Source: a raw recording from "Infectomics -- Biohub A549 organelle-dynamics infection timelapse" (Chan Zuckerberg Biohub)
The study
The archive films live A549 human lung adenocarcinoma cells carrying fluorescent reporters, uninfected or infected with a flavivirus, in 3D over time on Mantis, a combined label-free and light-sheet microscope. With this marker there are 45 dengue fields (five wells) and 9 uninfected fields (one well). Fields of one well can overlap, so they are not independent replicates.

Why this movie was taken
It is one of the dengue fields (MOI 5), part of a collection on organelle dynamics during infection, and was not chosen for what it shows. Left: fluorescence, green = TOMM20 (mitochondria), magenta = pAL40 (viral infection reporter). From general knowledge, not the record, sensors of this kind are anchored in the endoplasmic reticulum and move into the nucleus once cut by the viral protease. Right: label-free phase of the same field, one plane. 67 frames, 30 min apart, 4 to 37 h after infection (taking the archive's 'hours post perturbation' as the first frame); 0.227 µm per pixel. Fluorescence is a projection that may not span the cells' whole depth, with gamma 0.7 and fixed contrast; the brightest parts can saturate. Bleaching, drift and focus are uncorrected.

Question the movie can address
Do the reporter's location, the mitochondria and the cells' appearance change over this period, and if so when and in which cells?

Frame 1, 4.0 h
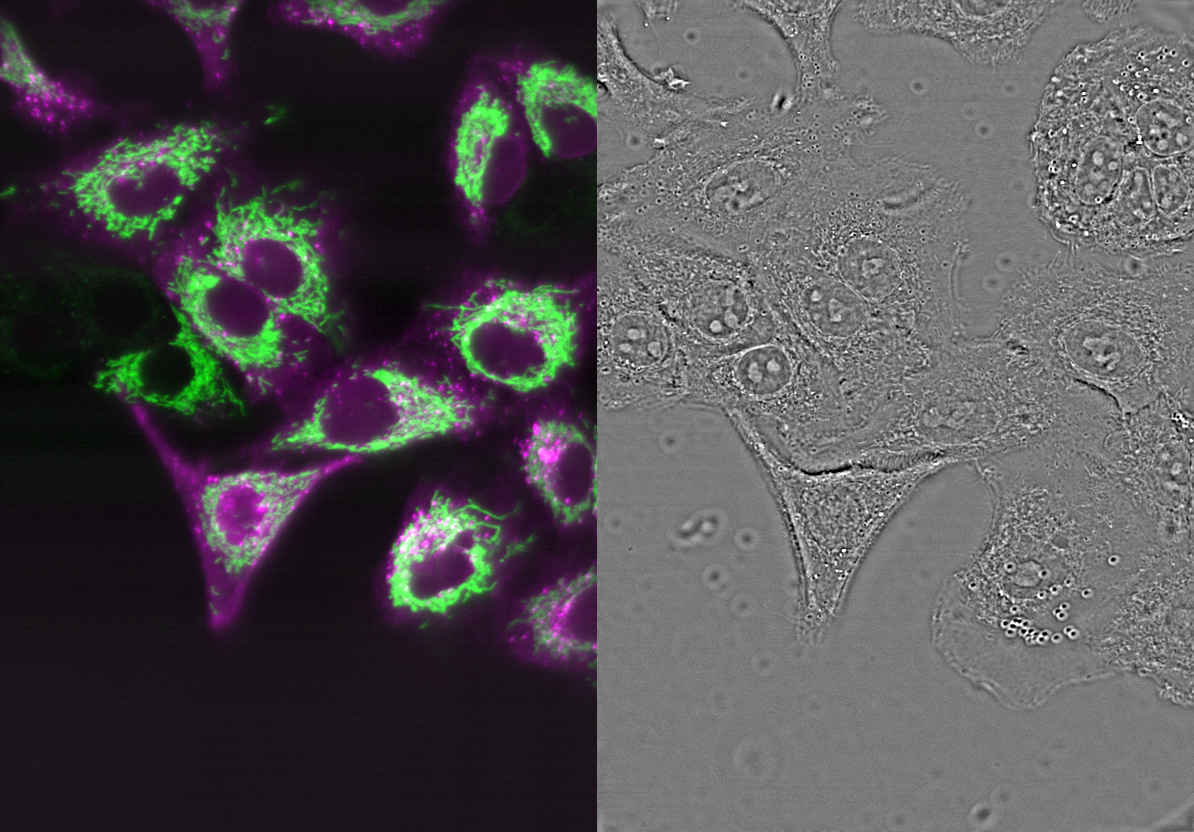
These are spread A549 lung epithelial cells early in a dengue challenge. TOMM20, in the mitochondrial outer membrane, outlines dense networks of mostly tubular mitochondria packed around each nucleus, with some long filaments reaching outward. Their continuity suggests that fusion and fission are still balanced. Phase shows flattened cells with intact nuclei and clear nucleoli, so there is no widespread cell damage. One spread cell holds a cluster of refractile droplets or vacuoles, and a compact, vesicle-rich group contains several nuclei; neither can be tied to infection from one frame.

In other work, dengue enters by endocytosis, translates its genome at the ER and builds replication compartments there. Its NS2B-NS3 protease processes the viral polyprotein and should also cut pAL40, sending the signal into the nucleus. Dengue proteins have been reported both to elongate and to fragment mitochondria, so either outcome is open.

At 4 h, pAL40 is mainly diffuse and punctate in the cytoplasm, with a dim nuclear haze in most cells that may be baseline or ER above and below the nucleus. The triangular cell already has stronger signal over its nucleus, but its compact shape could stack ER there, so cleavage is unproven. One cell with bright mitochondria has almost no pAL40 and probably cannot report infection.

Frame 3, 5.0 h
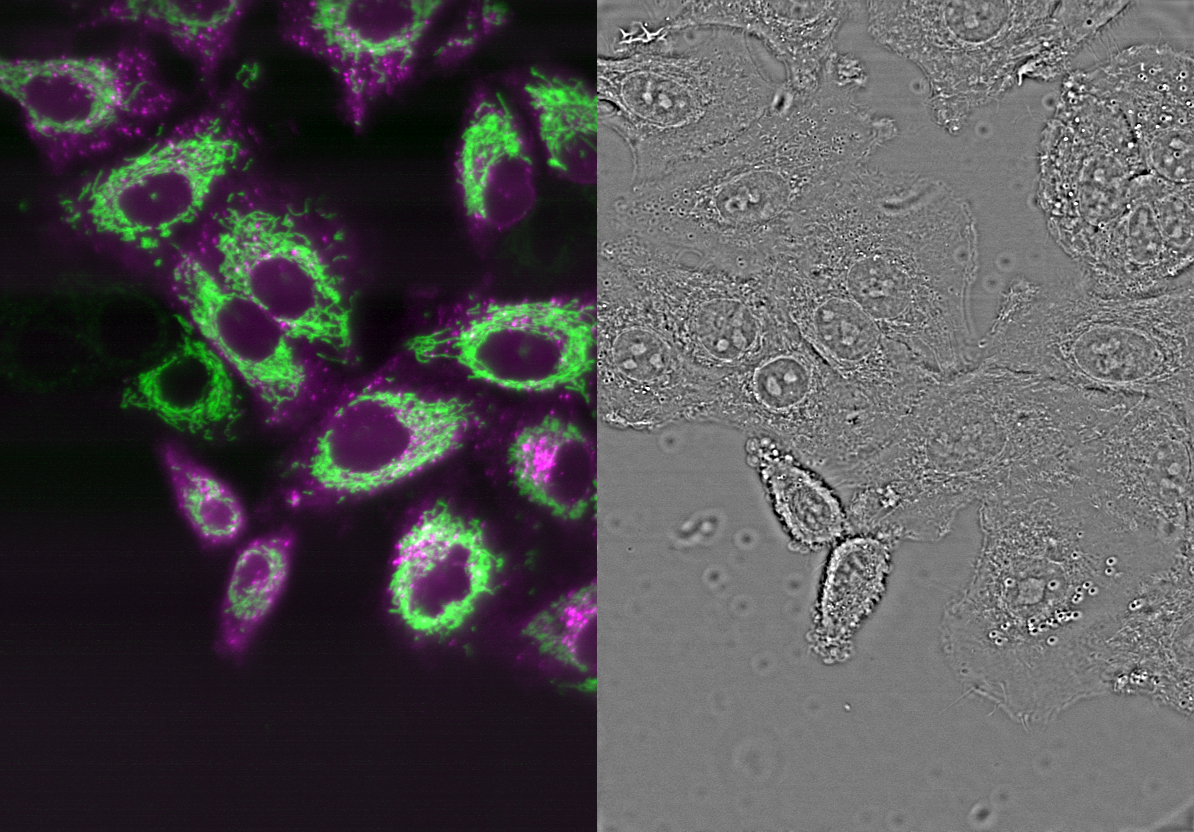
The triangular cell has divided. By 4.5 h it had pulled in and rounded up to a pinched, dumbbell outline, with thin retraction fibres still holding the substrate, which fits cytokinesis. By 5.0 h two small daughters lie end to end, each with its own nucleus, and blebs at their outer ends suggest cortical tension relaxing as they begin to respread. The compact shape at 4 h was therefore probably preparation for mitosis, and its nuclear-region pAL40 is even weaker evidence of cleavage.

TOMM20 shows both daughters inheriting mitochondria, shorter and dispersed during division and now gathering around each nucleus. In other cells, mitotic CDK1 activates DRP1 to fragment mitochondria for partitioning, so this need not be viral. Because mitosis opens the nuclear envelope, the daughters' modest nuclear pAL40 cannot be read as infection yet.

The neighbours keep tubular mitochondria, visible nucleoli and no clear rise in nuclear pAL40.

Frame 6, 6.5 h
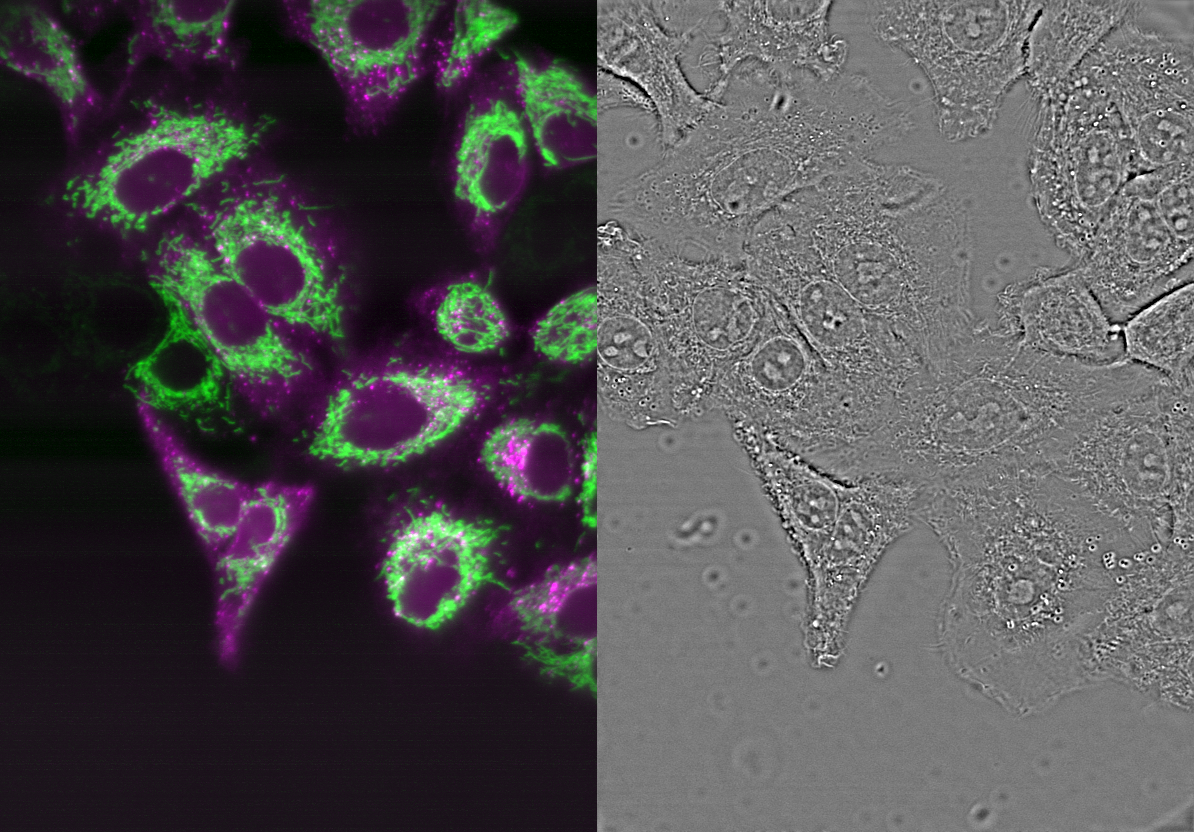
A second cell has now divided, so these cells are still cycling 6.5 h into the dengue challenge. At 5.5 h this cell, beside the central group, was still spread but narrowing to one long mitochondria-filled process. By 6.0 h it was a sphere, with TOMM20 in short, scattered pieces around a dark core that is probably the chromosomes. By 6.5 h two daughters are joined at a dense point, probably the midbody, and their mitochondria are already longer filaments caged around each cell body. This repeats the first division's sequence, which favours mitotic fission followed by refusion over viral fragmentation.

The first daughters have respread and pressed together side by side, with visible nucleoli and lengthening perinuclear mitochondria. Their nuclear pAL40 remains modest against bright cytoplasm, so it could be carried over from mitosis. In the non-dividing neighbours, mitochondria stay tubular and pAL40 stays cytoplasmic, with juxtanuclear clusters in some, so there is no convincing sign of protease activity yet.

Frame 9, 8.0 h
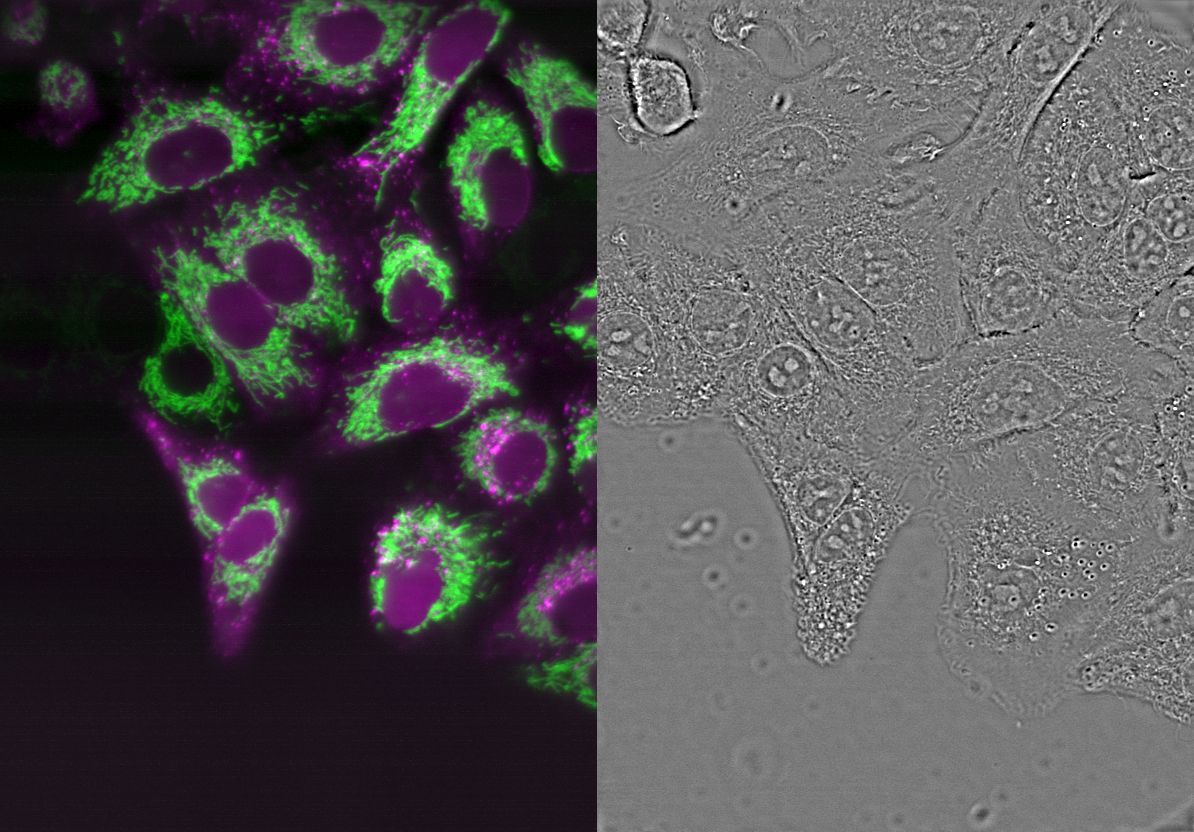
The first hint of viral protease activity appears, clearly in one cell only. In the droplet-containing spread cell, which has not divided since filming began, nuclear pAL40 is almost flat until 6 h, then roughly doubles by 8.0 h and stands out from its surroundings. This fits NS2B-NS3 releasing reporter from the ER, and a similar ER-anchored reporter began moving at about 8 h in dengue-infected cells but not in mock-infected ones [PMC9640912]. Mitochondria have also shifted off the nucleus, which could unmask signal, so a sustained rise is needed. Nuclear pAL40 holds steady in the first division's daughters, 3 h after mitosis, and most other neighbours remain near baseline.

The second division's daughters flatten, and their connecting bridge, drawn thin at 7.5 h, is no longer evident, suggesting abscission. In the inner daughter, the mitochondrial cage opens into a perinuclear cap of filaments beside a re-formed nucleus with nucleoli. Another cell at the field edge retracts and rounds, probably for mitosis. Elsewhere mitochondria stay tubular, even where nuclear pAL40 is rising.

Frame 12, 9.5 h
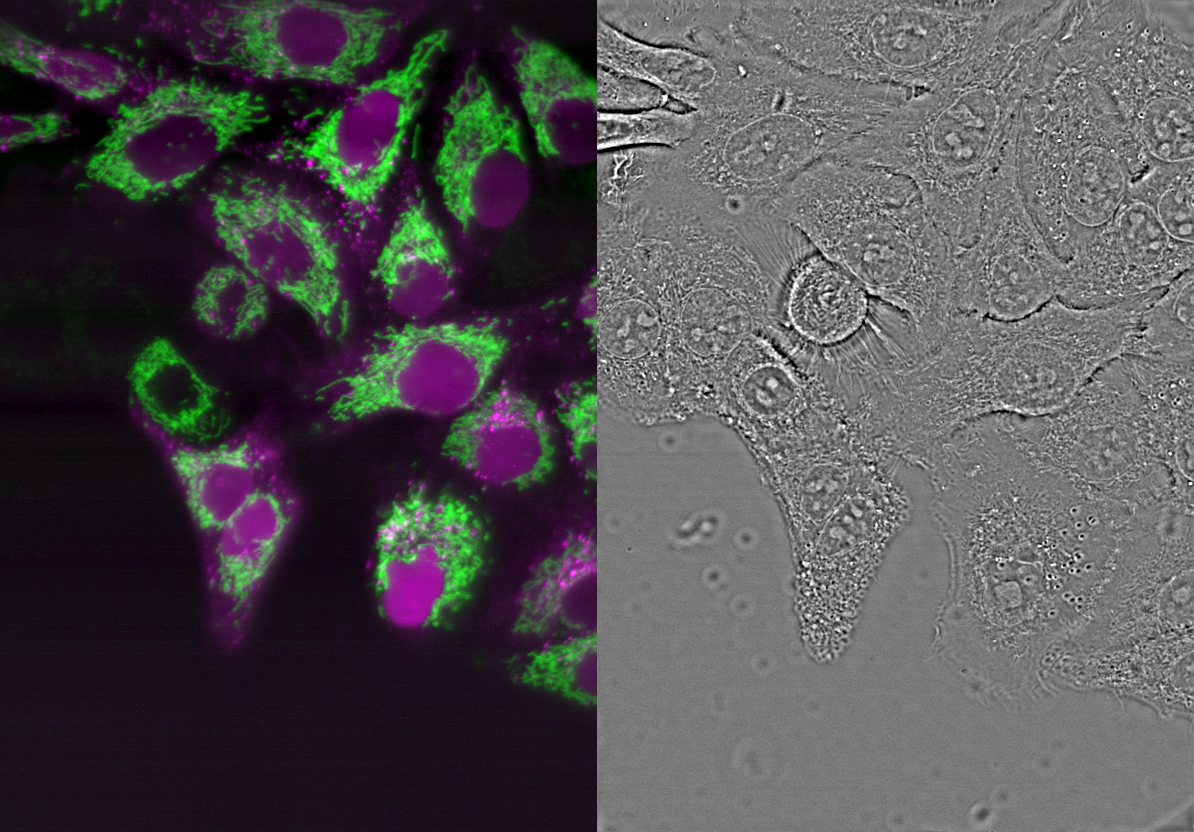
Protease reporting becomes convincing in the droplet-containing cell: nuclear pAL40 keeps rising through 9.5 h, without division, to about four times its 4 h level, and is the strongest in the field. Sustained accumulation fits NS2B-NS3 cutting the reporter faster than the cell clears it. Nuclei in uninfected fields filmed the same way stay dark, so baseline leakage is an unlikely cause. Smaller rises begin at about 8.5 h in the lower daughter of the first division, in the spread cell to the right of the central pair, which nearly doubles, and in the elongated cell above that pair, whose nucleus also changed shape. The central pair and most other neighbours remain near their starting level.

Another cell enters mitosis. One of the two central cells is flat at 9.0 h and spherical by 9.5 h, anchored by radiating retraction fibres. Its nuclear pAL40 disperses and short TOMM20 pieces surround a dark core, as expected once the nuclear envelope opens and fission prepares mitochondria for partitioning. The rounded edge cell has given way to two elongated cells, probably daughters. Non-dividing cells keep largely tubular mitochondria, including those with rising nuclear pAL40.

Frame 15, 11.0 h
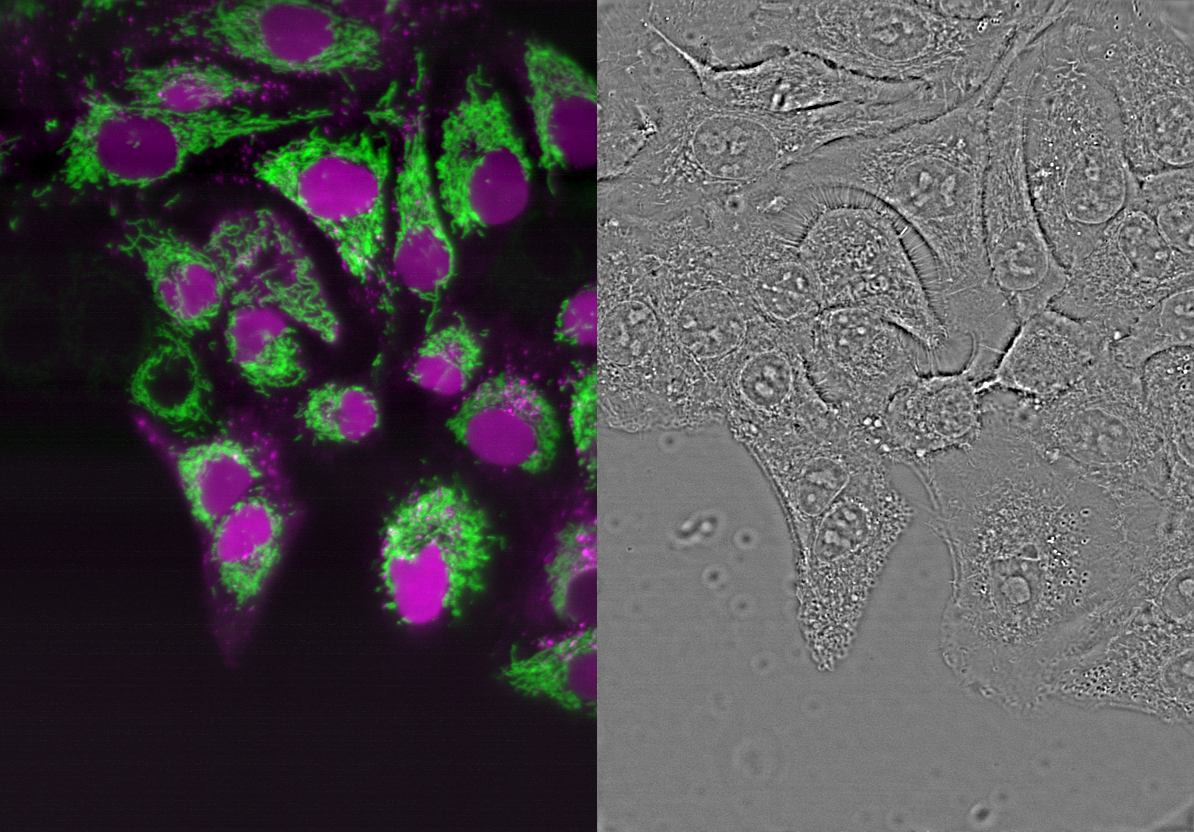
Two more divisions finish, and they show that part of pAL40 is already free to move. The cell rounded at 9.5 h has two daughters by 10.0 h. The spread cell to its right is flat at 10.0 h, a sphere with a central chromosome plate at 10.5 h, and two daughters by 11.0 h. Its nuclear pAL40 disperses when it rounds, then concentrates in both new nuclei within 30 min. ER-anchored reporter should not do this, so re-import of a soluble pool is likely. Daughters in uninfected fields filmed the same way keep dark nuclei, so this pool was probably made by viral cleavage rather than by mitosis itself. TOMM20 goes from short pieces back toward perinuclear filaments.

The remaining central cell now retracts, trailing fibres, as its nuclear pAL40 disperses, probably entering mitosis.

The droplet-containing cell stays brightest and is still climbing, well short of saturation. Nuclear pAL40 also strengthens in several undivided neighbours, consistent with spreading protease activity. The pAL40-poor cell keeps a dark nucleus. Undivided cells retain mostly tubular mitochondria, without obvious cytopathic damage.

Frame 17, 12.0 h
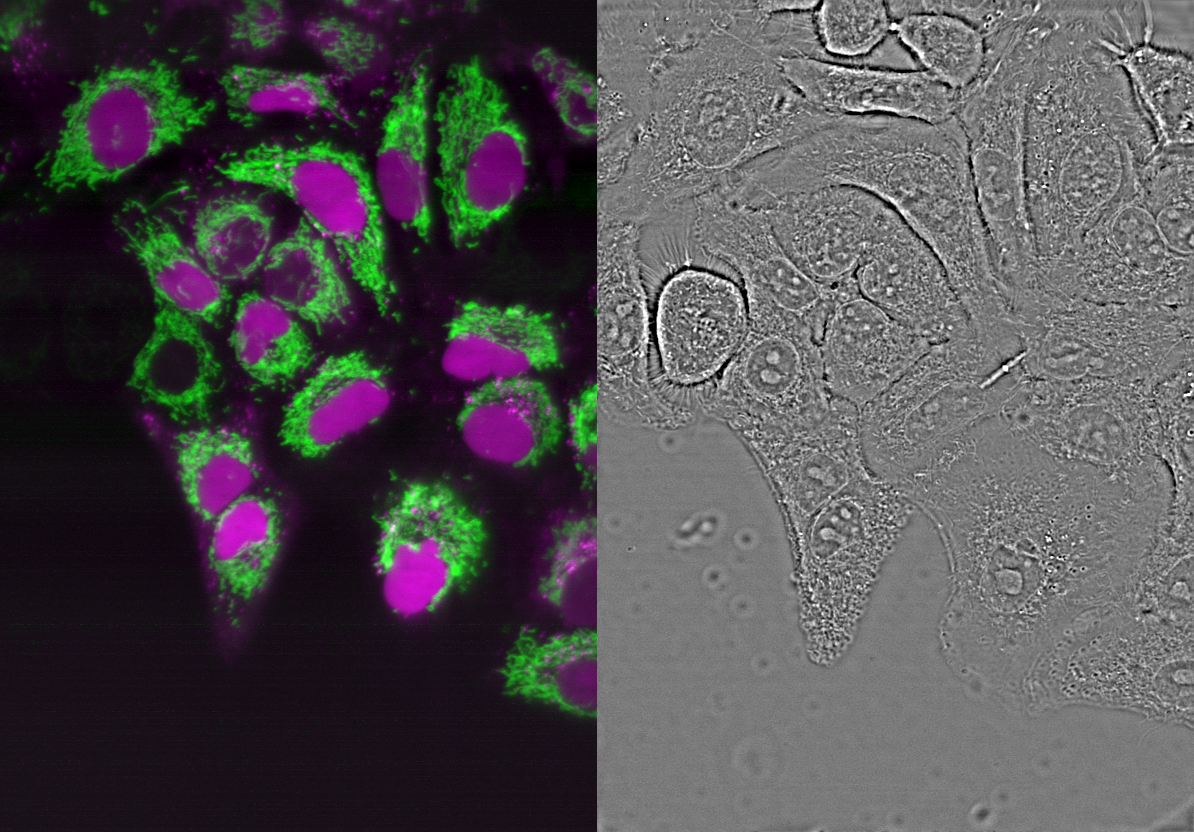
The cells keep cycling, and their newborn nuclei refill with pAL40 unevenly. The retracting central cell did divide: two daughters are present by 11.5 h, and by 12.0 h they have flattened, with filamentous mitochondria caging nuclei that hold only dim pAL40. The pair born at 11.0 h had concentrated reporter at first appearance, and its nuclei now grow to about four times the central pair's brightness, with mitochondria spread back into dense caps and a thin refractile bridge remnant apparently still between them. This difference suggests unequal soluble pools, perhaps from unequal protease cleavage, though import timing or expression could also explain it.

A cell at the upper edge goes from flat to retracted to two joined daughters within an hour, losing its nuclear pAL40 as it retracts. Another near the upper right corner now does the same, and an essentially unlabelled cell rounds up on retraction fibres. The droplet-containing cell still gains nuclear pAL40, more slowly than before 11 h. Undivided cells keep tubular mitochondria.

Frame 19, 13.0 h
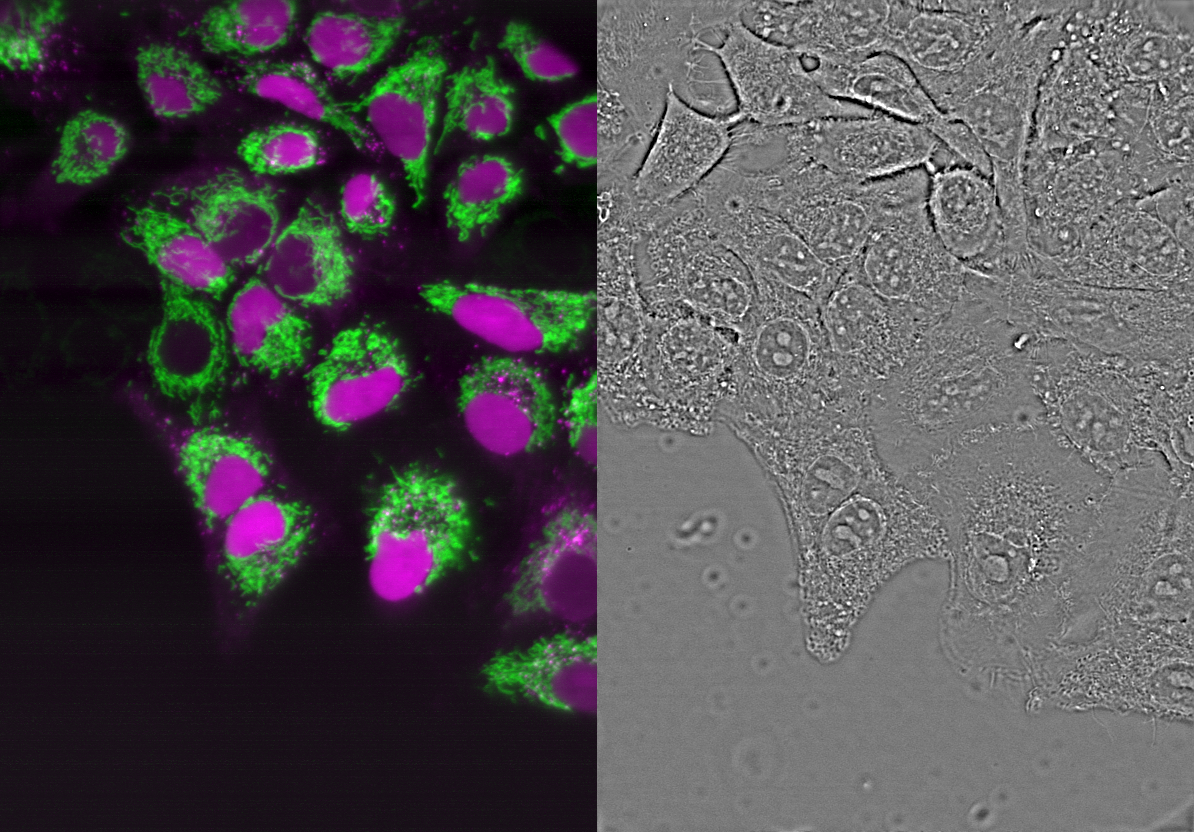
A wave of division sweeps the upper part of the field, and the cells' soluble pAL40 passes to their daughters. The large upper-left cell, the elongated cell above the central group and a spread cell to its right all lose concentrated nuclear pAL40 by 12.5 h, as they retract or round and TOMM20 breaks into short pieces. Each has two daughters by 13.0 h, with reporter back in the nuclei and mitochondria lengthening around them. The unlabelled cell also divides and respreads.

The daughters of the elongated cell, whose nucleus was bright, are already brighter than the dim central pair born by 11.5 h. Slow import therefore explains that pair's dimness less well; a smaller inherited soluble pool is likelier, though compact new nuclei also concentrate signal.

In the 11.0 h pair, the bridge remnant shrinks to a compact body as the cells move apart, suggesting abscission. One of them now has shorter, clumped mitochondria without rounding, an early hint of remodelling that needs to persist. Cells with bright nuclear reporter still look healthy in phase.

